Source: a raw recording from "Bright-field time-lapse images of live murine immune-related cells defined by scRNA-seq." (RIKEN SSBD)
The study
Single live mouse cells were filmed in bright field, then isolated by an automated cell picker and profiled by single-cell RNA sequencing, which gave each cell its type. One set covers three cell lines (T cell, leukemia, hematopoietic progenitor); the other covers primary peripheral blood mononuclear cells (CD4+ T, CD8+ T and B cells).

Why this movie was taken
It is one recording of many in the primary blood set, a collection that pairs label-free movies with sequencing-defined cell types; it was not chosen for a particular event. It shows one cell typed as a B cell. No treatment, stimulus or control is recorded; medium, temperature and substrate are unknown. Greyscale transmitted light, Nikon Ti2-E inverted microscope, 20x objective, one focal plane; brightness is optical contrast and depends on focus, not a reporter. 30 frames, 1 min apart, 0 to 29 min. The field is a 32 x 32 µm crop, enlarged 4x (0.08 µm per pixel as shown), with fixed contrast and no averaging. The crop appears re-centred on the cell in each frame (inferred), so travel cannot be read from position. Any other cell in view is of unknown type.

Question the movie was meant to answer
What do the shape, outline and internal texture of this B cell look like in bright field over 29 min, and do they change?

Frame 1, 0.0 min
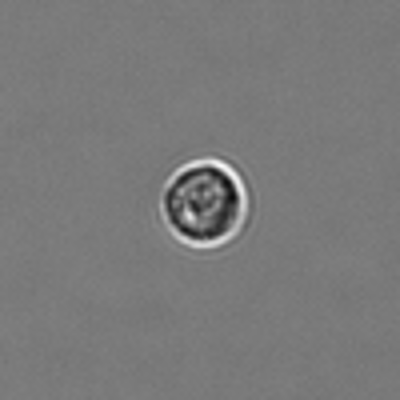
The subject is a single mouse blood B cell, a lymphocyte that in the animal circulates until its surface B-cell receptor meets antigen. A resting B cell is mostly nucleus: dense, clumped chromatin filling much of the volume, wrapped in a thin shell of cytoplasm with a few mitochondria and vesicles. Beneath the membrane, a contractile actin–myosin cortex, tied to the membrane by ezrin-family linkers, keeps a suspended lymphocyte round. When lymphocytes polarise, adhere or respond to receptor signals, that cortex is locally loosened and rebuilt, giving ruffles, a leading edge or a trailing uropod. Sequencing gave this cell its identity; the unlabelled movie asks whether its outline and interior hold steady or remodel over half an hour without any recorded stimulus.

At the start the cell appears quiescent and under even cortical tension. It is nearly circular, about 6 µm across, typical of a small resting lymphocyte, with a smooth, unbroken edge and no protrusion, bleb or uropod. Its mottled interior probably combines chromatin clumps with overlying organelles; one refractile spot off-centre could be a vesicle, a granule or a nuclear indentation, since bright field cannot separate them. The sharp, intact boundary suggests a live cell, though one frame cannot prove it.

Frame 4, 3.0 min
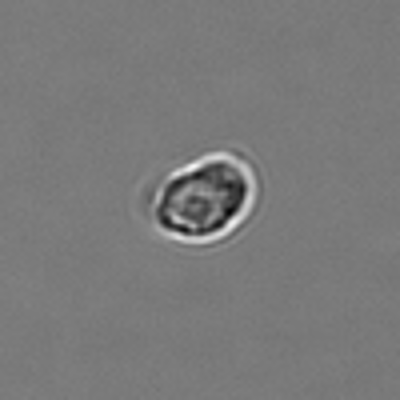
The B cell breaks its symmetry and begins to polarise, so the even cortical tension inferred at the start was only momentary. By 1 min one side tapers slightly. At 2 min the opposite flank squares off into a corner, and by 3 min that side has become a broad, blunt lobe, leaving an ovoid cell about 7.5 by 5 µm with a shallow dent along one flank. Lengthening and narrowing together is what a roughly constant volume requires. Most of the change comes in the last minute, a pace that fits actin remodelling. Probably the cortex weakened or actin polymerised beneath the lobe, while myosin contraction elsewhere pushed cytoplasm into it; the dent may mark a contractile band.

The rounded, mottled region, probably including the nucleus, now lies toward the narrower end. This does not identify the rear: migrating leukocytes usually carry the centrosome behind the nucleus and can place the nucleus toward the front [PMC7900162]. A faint shadow beyond the narrow end could be a thin uropod or only diffraction. The outline stays intact, without the scattered blebs typical of apoptosis. Neither a trigger nor locomotion can be established here.

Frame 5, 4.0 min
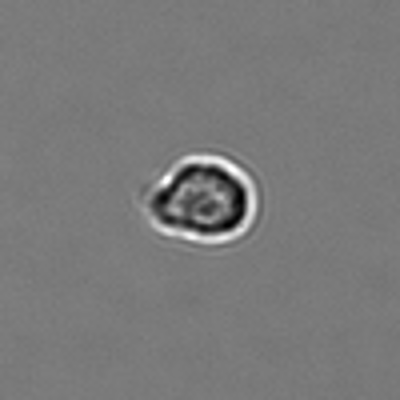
The B cell stays polarised but redistributes its contents within a minute, changing from an ovoid into a pear with a rounded body and a short, tapering end. The blunt lobe seen at 3 min no longer stands apart from the body, and shallow dents now flank the narrow end on both sides. Overall length stays near 7.6 µm, so the cell has reshaped rather than clearly grown. Probably actomyosin squeezed the narrow end, while cytoplasm and perhaps the nucleus moved into the softer lobe.

The mottled region now sits mainly in the broad body, so its position near the narrow end at 3 min was transient and cannot tell front from rear. The faint shadow persists just beyond the taper, making a small uropod more plausible, although diffraction remains possible. In migrating lymphocytes, RhoA–ROCK–myosin II contraction shapes such a rear. Here the taper could instead be a new protrusion, or the cell could have rolled. The heavier dark rim may reflect rounding or focus.

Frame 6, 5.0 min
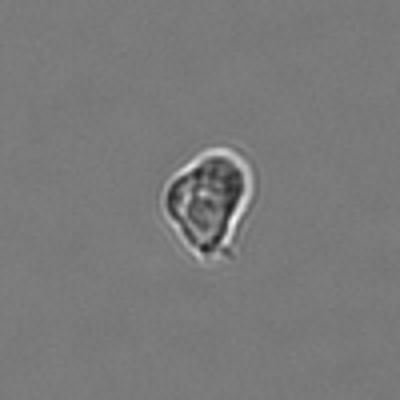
The B cell sharpens its polarity, now forming a wedge about 8 µm long with a broad, rounded cap, a shouldered flank and a narrow tip. The long axis has turned by roughly a quarter-turn within a minute. Either the whole cell pivoted, perhaps around an attached tip, or its cortex relaxed in one place and contracted in another to build a new axis; one-minute sampling cannot separate these.

A small stub, about 1 µm long, now projects beside the narrow tip. Because the faint shadow at 3–4 min also lay at the narrow end, diffraction alone now looks less likely, and a small uropod or retraction fibre more plausible, although adherent debris remains possible. If the tip is the rear, myosin II is probably squeezing it while actin supports the cap, but travel cannot confirm this.

The thinner dark rim and clearer interior suggest flattening or a focus shift. A rounded inner contour toward the taper may be part of the nucleus, and the granular cap organelle-rich cytoplasm.

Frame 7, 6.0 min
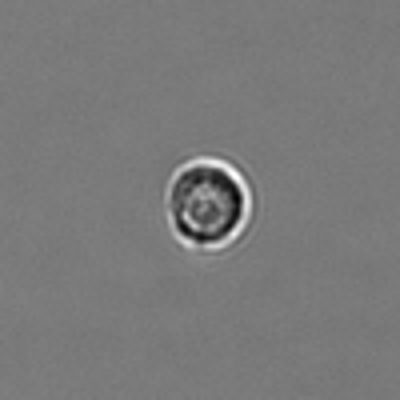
The B cell abandons its polarised shape within a minute and rounds up, so the wedge was a reversible state rather than a lasting commitment to migration. It is now nearly circular, about 6 by 6.5 µm, without the shoulder or taper. Probably the actin supporting the cap disassembled or its attachment weakened, and myosin tension spread around the cortex pulled the cell toward a sphere. An elongated cell tipping upright and seen end-on could look similar.

The small stub is gone. Retraction of a uropod or fibre fits the simultaneous rounding, but detached debris or a part now out of focus cannot be excluded. Only a slight gap in the outline and a faint blur remain near the former tip.

The heavier dark rim fits a thicker, rounder cell, though focus contributes. A rounded core now sits within a paler ring, perhaps nuclear structure recentring, but optical rings could mimic this. The smooth, unblebbed edge gives no sign of apoptosis.

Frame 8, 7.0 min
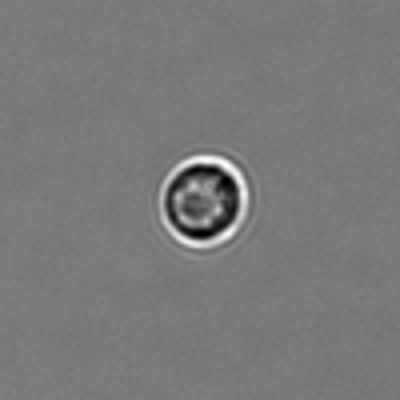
The B cell completes its rounding and holds that shape, so the collapse of polarity at 6 min was not just a passing pose between two elongated forms. It is now almost circular, about 6 µm across, and its boundary has closed where the former tip left a gap and blur. Probably the last remnant of the tip or uropod was drawn in and the actomyosin cortex became continuous there, evening out tension around the cell. The circle is wider than the ovoid was across its short axis at 3 min, about 5 µm, so an end-on view of that same shape is unlikely.

The interior is still rearranging beneath this quiet edge. The darker core stays about as far off-centre as at 6 min, within a paler, beaded ring, but a dense patch now lies near the membrane opposite it. The core is only about 2 µm wide, too small to be the whole nucleus of a lymphocyte that is mostly nucleus; it may be part of the nucleus or an optical effect. Organelles may have gathered to one side, or the cell may have rotated a little. The stronger, more even rim fits a more spherical cell, but a focus change could also alter the rim and internal pattern.

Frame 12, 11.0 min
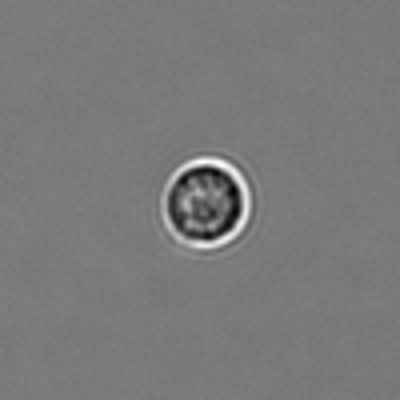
The B cell resumes shape change only briefly and returns to its round state, so rounding at 7 min was neither a permanent shutdown nor yet a return to sustained polarity. It remains almost circular at 8 min, lengthens to a mild oval of about 6.6 by 5.5 µm at 9 min, and is round again, about 6 µm across, at 10 and 11 min. Probably the cortex softened or contracted unevenly for a moment, then actomyosin tension evened out again; a slightly elongated cell rolling into and out of side view would look similar.

A small irregularity appears just outside the membrane at 8 min, and another on a different flank at 9 min. This weakens my reading that the last surface remnant was gone by 7 min: a short projection may persist and swing in and out of view, though drifting debris is possible. The internal mottling also shifts, fitting rotation or organelle movement, with focus contributing. The smooth final edge shows no blebbing.

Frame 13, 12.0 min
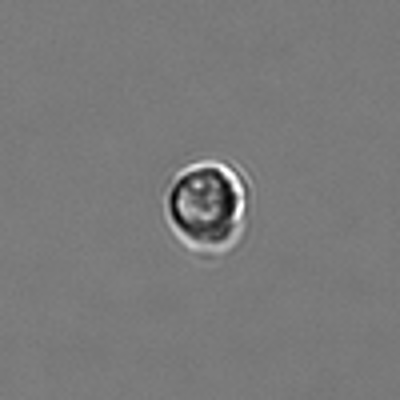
The B cell breaks symmetry again within a minute, so the roundness at 10–11 min was a pause between shape changes, not a settled state. It is now a slight oval, about 6 by 5.5 µm, with a blunt, low lobe at one end and a notch on one flank where lobe meets body. Probably the cortex weakened there, or actin polymerised beneath it, and cytoplasm moved in while myosin tension kept the rest round.

The rounded, paler interior, likely including the nucleus, stays in the main body, while a darker, granular crescent fills the lobe. This suggests that cytoplasm and organelles, rather than the nucleus, occupy it. The lobe's softer edge fits a thinner region, though tilt or focus could do the same. It could be an early leading edge, a forming uropod, or an existing asymmetry rolled into view. A single broad lobe does not resemble the multiple blebs of apoptosis.

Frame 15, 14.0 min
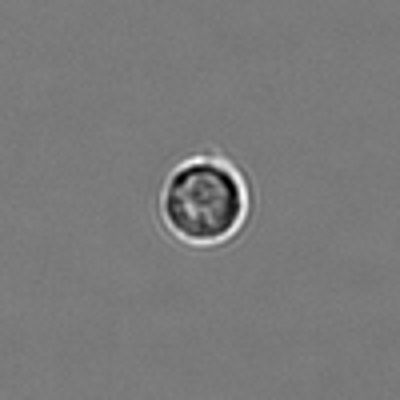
The B cell retracts its lobe within a minute and stays round, so the asymmetry at 12 min was another brief excursion rather than the start of a stable front or rear. By 13 min the notch has gone and the outline is an even circle about 6 µm across, which persists at 14 min. Probably cortical actin reassembled beneath the lobe and myosin tension drove its cytoplasm back into the body; the lobe rolling out of view could look similar.

The darker granular material still lies mostly on the lobe's former side, while a rounded core, perhaps nuclear, sits toward the opposite side. That modestly favours retraction over a large roll, although the finer internal pattern changes with shape and focus.

At 14 min a faint nub appears just outside the membrane, roughly opposite the former lobe, beside a slight break in the rim. It may be a small projection returning to view, a new one, or debris. The edge is otherwise smooth and unblebbed.

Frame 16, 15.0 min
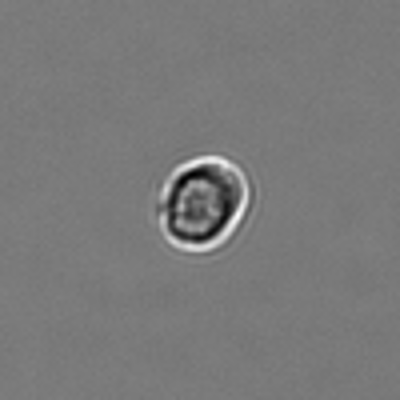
The B cell pushes out again within a minute, ending the 13–14 min pause. It is now an oval of about 7 by 5.5 µm, with a broad, low lobe toward one end. A paler crescent fills this lobe outside the dark border of the rounded interior. It is probably thin cytoplasm entering where the cortex has loosened or actin is polymerising, while the nucleus stays in the main body. The smoother, straighter flanks fit myosin tension holding the rest of the cell.

Roughly opposite the lobe, a small dark spot interrupts the rim. If it is the nub seen at 14 min, the cell has turned by about a quarter, and the lobe could be re-forming near the same pole as at 12 min, suggesting a lasting front–rear bias beneath the fluctuating shape. That remains a guess: the interior pattern has changed too much to track, and the spot could be a new pinch or debris. The single lobe and otherwise intact edge still show no apoptotic blebbing.

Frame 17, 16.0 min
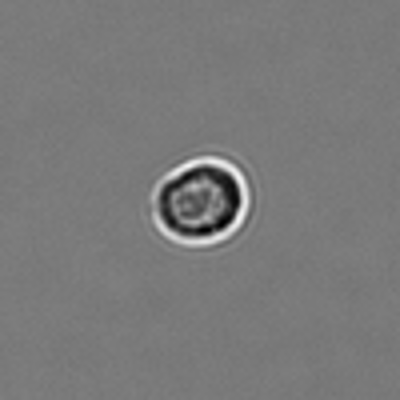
The B cell draws in its lobe within a minute but does not return to a circle, so some asymmetry outlasts this retraction, unlike at 13 min. It is now a blunt egg of about 6.5 by 5.5 µm. The pale crescent is gone, and a thick dark border fills the former lobe's side, which fits a thin protrusion pulled back into a thicker, rounded flank, although focus also affects this border. Probably the lobe's actin support was lost and cortical myosin drew its cytoplasm inward.

The narrower end now lies where the dark spot interrupted the rim, beside a flattened, slightly dented flank. The spot has faded, leaving only a weaker rim, so it may have been a small projection withdrawn or moved out of focus. Local contraction could be forming a rear here, modestly supporting the suggested front–rear bias, but a roll could also produce this view. The darker core sits slightly toward the narrow end; it is too small to be the whole nucleus and could be a part of it or an overlying structure.

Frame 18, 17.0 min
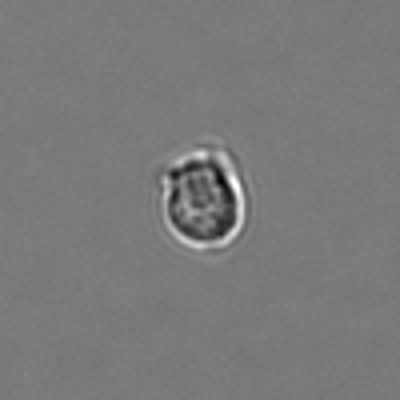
The B cell re-polarises within a minute, so the asymmetry left at 16 min was renewed rather than fading. It is again an egg of about 6.7 by 5.4 µm, little changed in size, but its long axis has turned by roughly a quarter-turn. The darker core still lies toward the narrower end, which favours the cell pivoting with its polarity intact over building a new axis.

The narrow end is now blunt and pinched, with a small dark knob and notch at one corner and a second break in the rim nearby. The knob may be the spot that faded at 16 min, so withdrawal is now less certain than loss of focus. Probably myosin gathers the cortex here into folds or a short uropod, though small ruffles could look the same.

The opposite end is smooth, with a thinner rim and granular interior, fitting slight flattening or refocusing. In migrating lymphocytes many organelles sit behind the nucleus, so this granular end is not clearly the front. No widespread blebbing appears.

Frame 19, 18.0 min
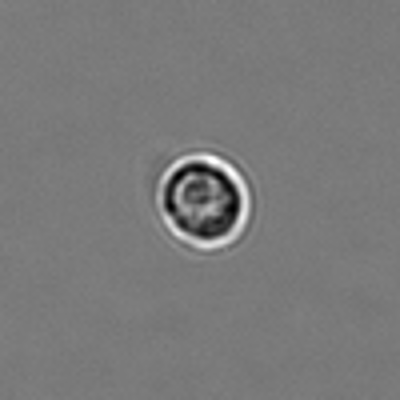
The B cell loses its pinched end within a minute and relaxes only partway toward a circle, so the contraction at 17 min did not mature into a stable rear but some elongation remains. It is now a smooth, mild oval of about 6.4 by 5.7 µm, with the knob and notch gone and the rim closed across both breaks. Probably the folded cortex there relaxed or the small projection was drawn in, and actomyosin tension became more even around the cell. The thick dark border now spanning the former narrow end fits a fuller, rounder flank, though a focus change would also thicken it.

The darker core remains toward that end, and granular material still lies opposite. This favours reshaping in place over a large roll, and suggests that some internal asymmetry outlasts the outline's sharp polarity. The core also looks compact where it was elongated at 17 min; at about 2 µm wide it cannot be the whole nucleus, and the change may reflect tilt or focus as much as movement of chromatin or organelles. One flank remains slightly flattened, without blebbing.

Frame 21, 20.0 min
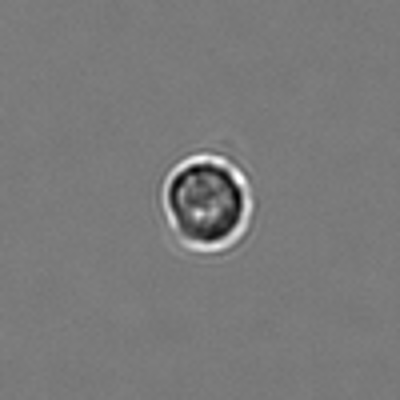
The B cell holds its mild oval for two more minutes while its cortex goes from smooth to uneven, so the relaxation after 17 min stops short of a full circle. It measures about 6.4 by 5.7 µm at 19 min and nearly the same at 20 min, and what changes is the edge: smooth at 19 min, it has by 20 min one shallowly dented flank and small kinks in the rim roughly opposite. Probably myosin tension rose locally at these sites, or the cortex loosened between them, without elongating the cell further. No distinct lobe or uropod forms, and a faint shadow just outside the kinked rim could be a thin projection or only diffraction.

The darker core stays on the same side throughout, supporting local cortical reshaping over a large roll. It looks compact and ring-like at 19 min but diffuse at 20 min, so its apparent shape is sensitive to focus or tilt. A refractile spot beside it brightens, perhaps a vesicle or nuclear fold coming into focus. The granular material opposite smooths into an even dark band, fitting organelle movement or refocusing.

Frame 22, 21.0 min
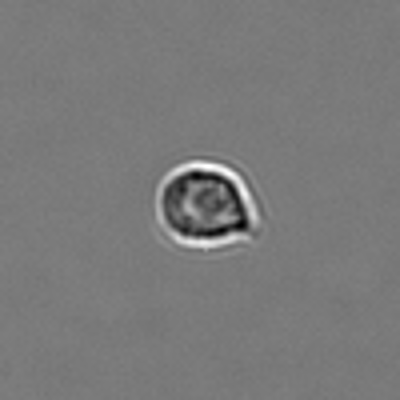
The B cell re-polarises strongly within a minute, so the mild unevenness at 20 min came just before a new excursion. It is now a teardrop of about 7 by 5.4 µm, with a rounded cap, one straight flank and the other slightly hollowed before a sharp tip. Probably myosin is drawing the cortex into a short uropod, although a tether pulling on the membrane, or a new actin-driven protrusion, could make the same point.

The darker core, the pale area beside it and the granular crescent have all shifted together by about a quarter-turn. This fits the cell pivoting, and the same turn would bring the kinked rim of 20 min to the tip. The faint shadow there was therefore more likely a real projection than diffraction; the rim is again open at the tip, with faint material just beyond.

The core again lies nearer the narrow end, as at 16–17 min, supporting a lasting internal bias. The rest of the edge is unblebbed.

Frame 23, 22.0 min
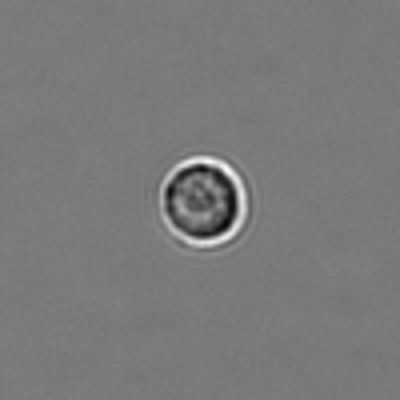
The B cell collapses its teardrop into a sphere-like form within a minute, so even that sharp point was not a stable uropod. The outline is now an even circle about 6 µm across, with the hollowed flank filled out and the rim closed where the tip had opened it. Probably the tip's actin support or attachment gave way, and cortical actomyosin pulled the membrane and cytoplasm back into the body. The circle is slightly wider than the teardrop was across its short axis, as expected if a similar volume rounded up, which favours retraction over an elongated cell tipped end-on.

The darker core now lies near the centre within a mottled pale ring, and the granular crescent is no longer distinct. This weakens my claim of a lasting internal bias: organelles may have spread more evenly and the core, only a small part of the nucleus at most, recentred, although an end-on view or refocusing would also hide their polarity. The smooth edge shows no blebbing.

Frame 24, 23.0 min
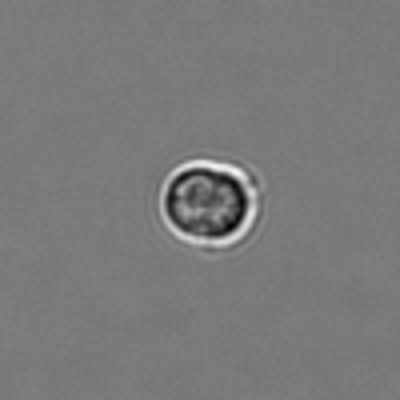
The B cell breaks symmetry again within a minute, so the sphere-like form at 22 min was another pause, not the end of remodelling. It is now an oval of about 6.5 by 5.5 µm, with a shallow notch on one flank and a broad, low lobe to one side of it. Probably the cortex softened or actin polymerised under the lobe, while myosin gathered the cortex at the notch; an elongated cell rolling back into side view could look similar.

The darker core sits in the opposite half under a pale arc, while mottled material fills the lobe, fitting cytoplasm and organelles moving into it, though the core is too small to show where the nucleus as a whole lies. A small dark spot interrupts the rim on the lobe, and a fainter irregularity lies on the flank opposite the notch. Two sites at once suggest separate small folds or projections, so one persistent remnant need not explain every earlier nub, though debris is possible.

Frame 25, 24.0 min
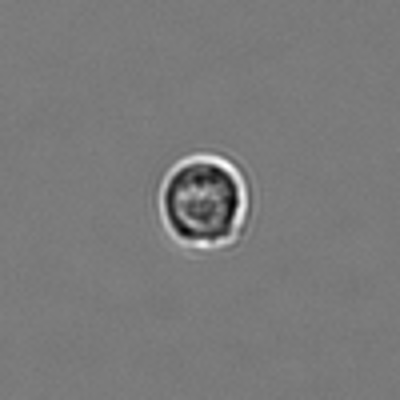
The B cell draws in its broad lobe within a minute but stays asymmetric, becoming a dome of about 6 by 6.5 µm with one flattened end. That end is bounded by a sharp corner beside a straightened flank, and its rim is nicked and uneven. Probably the cortex supporting the lobe contracted while myosin gathered membrane into folds here, possibly an early rear. A brief attachment or small ruffles could make the same corner. The opposite side is smooth and round, as expected under even cortical tension.

The darker core and the pale arc beside it now lie near the flattened end, with dark granular patches opposite, roughly reversing the layout at 23 min. The arc and the nick also appear in swapped order around the rim, which fits the cell rolling over better than pivoting in the plane, although matching these features is uncertain. If it rolled, part of the lobe's apparent loss is a change of view. The core again sits at the more contracted end, modestly reviving the internal bias I doubted at 22 min.

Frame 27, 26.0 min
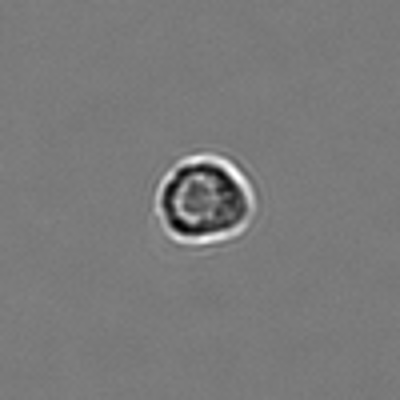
The B cell rounds up while carrying a thin surface projection, then re-polarises on the opposite side, so cell-body tension and local membrane extension can coexist. At 25 min the body is an even circle about 6 µm across, but a dark knob and faint curved edge reach about 1 µm beyond one flank. They probably belong to a small ruffle, membrane fold or short uropod. Their continuity with the rim makes loose debris less likely, though a bleb or stuck fragment remains possible.

By 26 min the projection is gone, leaving a slight kink nearby, and the cell is a rounded triangle of about 6.8 by 5.9 µm. The new lobe arises where a dark band thickened the flank at 25 min, and granular cytoplasm fills it, while the core stays on the projection's former side. This layout favours reshaping in place over a large roll in this last minute, and modestly supports the internal bias. Probably the cortex yielded at the lobe while myosin gathered it opposite, but which end is front remains unknown.

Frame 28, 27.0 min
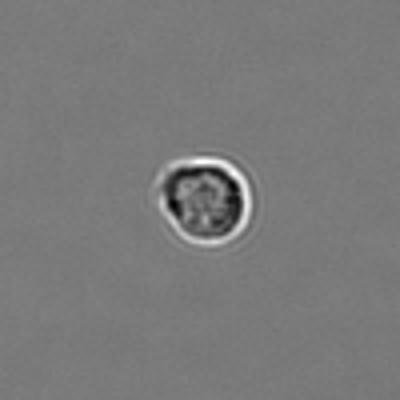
The B cell pulls its broad lobe back within a minute while the opposite side gathers into a small corner, so it trades one asymmetry for another instead of rounding up. It is still about 6.7 by 5.7 µm, as elongated as at 26 min, but the extra length now comes from the corner. A thick dark border lines the smooth flank where the lobe stood. This fits thin cytoplasm drawn into a fuller body, probably by cortical actin re-forming there under myosin tension.

At the new corner the rim is split, and a faint flap of it extends just beyond the body, next to a straightened flank. It is probably a membrane fold, small ruffle or short uropod. It lies near the kink of 26 min, on the side that bore the projection at 25 min, so that projection may have been folded in or out of focus rather than lost. Its return modestly supports a persistent cortical site.

The compact core has blurred into a mottled interior, through rearrangement, tilt or refocusing, so the core's link to the contracted end cannot be tested here. No widespread blebbing appears.

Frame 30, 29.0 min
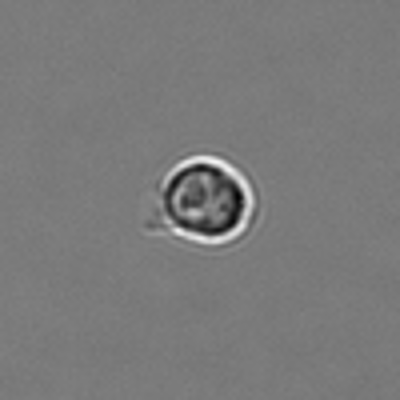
The B cell rounds up completely, then extends a thin process while its body becomes only mildly oval, so local membrane extension again proceeds without strong polarisation of the whole cell. At 28 min the corner and flap are gone and the outline is an even circle about 6 µm across. By 29 min a slender process reaches about 1.5–2 µm beyond one flank of a body about 6.4 by 5.6 µm, and the rim beside it is weak, with faint material there that may be a thin fold. It could be a short uropod, an actin-filled protrusion, or a tether to the substrate; its continuity with the rim makes loose debris less likely.

The darker core sits on the process's side, with a heavy dark band opposite, as at 28 min. This favours reshaping in place over a large roll and supports the internal bias, untestable at 27 min. Over 29 min the cell repeatedly changed shape without settling into stable polarity or showing widespread blebbing, which fits a live, active cortex, though no trigger or function can be assigned.

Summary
A small blood B cell is mostly nucleus in thin cytoplasm, enclosed by an actin–myosin cortex: even tension rounds the cell, while local weakening or actin growth lets one side bulge. This cell alternated between those states, usually within a minute. It was round at 0 min, polarised from 3 to 5 min into an ovoid, pear and wedge up to about 8 µm long, and rounded up at 6–7 min. Briefer, milder excursions followed at 9, 12 and 15–17 min, and a mild oval persisted at 18–20 min. It formed a teardrop at 21 min, was round at 22 min, and reshaped again at 23–24 and 26–27 min. Small surface projections came and went, at 25 min from a round body and at 29 min from a mildly oval one. Probably actin protrusion and myosin contraction competed without either fixing a lasting front and rear. Rolling or turning probably added to some changes. No widespread blebbing appeared, which fits a live cell. Travel, trigger and function remain unknown.

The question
The movie answers partly. For the outline, the answer is clear: this B cell keeps returning to a near-circle about 6 µm across (12 of 30 frames, including 0, 7, 22 and 28 min), but is mildly oval in 11 frames and clearly elongated in 7 (3–5, 15–17, 21 min). Much of this is true deformation: round frames are 5.7–6.2 µm across, wider than the 5.1–5.6 µm short axis of the elongated ones, as expected if a similar volume lengthens and narrows, and not if a fixed elongated cell merely tips on end. The interior stays mottled, often with a darker core about 2 µm wide and granular material opposite, and its pattern differs between frames. Whether organelles moved is not answered, because focus and tilt alter the same texture, and the core is too small to be the whole nucleus. One cell cannot represent B cells generally: in the same set, one B cell stayed near-circular through large focus changes, and another was largely round until about 21 min, then reshaped.

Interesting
1. The cell repeatedly polarised and rounded up within one or two minutes. This could mean a cortex poised near instability, or intermittent attachment. I am fairly sure of the shape changes, but unsure of the cause. Faster three-dimensional imaging of F-actin and myosin II, with ROCK or Arp2/3 inhibition on adhesive and non-adhesive substrates, would separate these.

2. Thin projections extended while the body was round or only mildly oval (25, 29 min). They could be ruffles, a short uropod or tethers, suggesting local membrane extension without strong whole-cell polarity. I am moderately sure they belong to the cell. Membrane and F-actin labels, plus ezrin-family staining, would identify them.

3. The darker core often lay toward the narrow or projecting side (16–18, 21, 24–26, 29 min), but was near-central at 22 min and hard to place at 27 min. This could reflect an internal polarity that outlasts shape. My confidence is low; nuclear and centrosome labels tracked in three dimensions would test it.

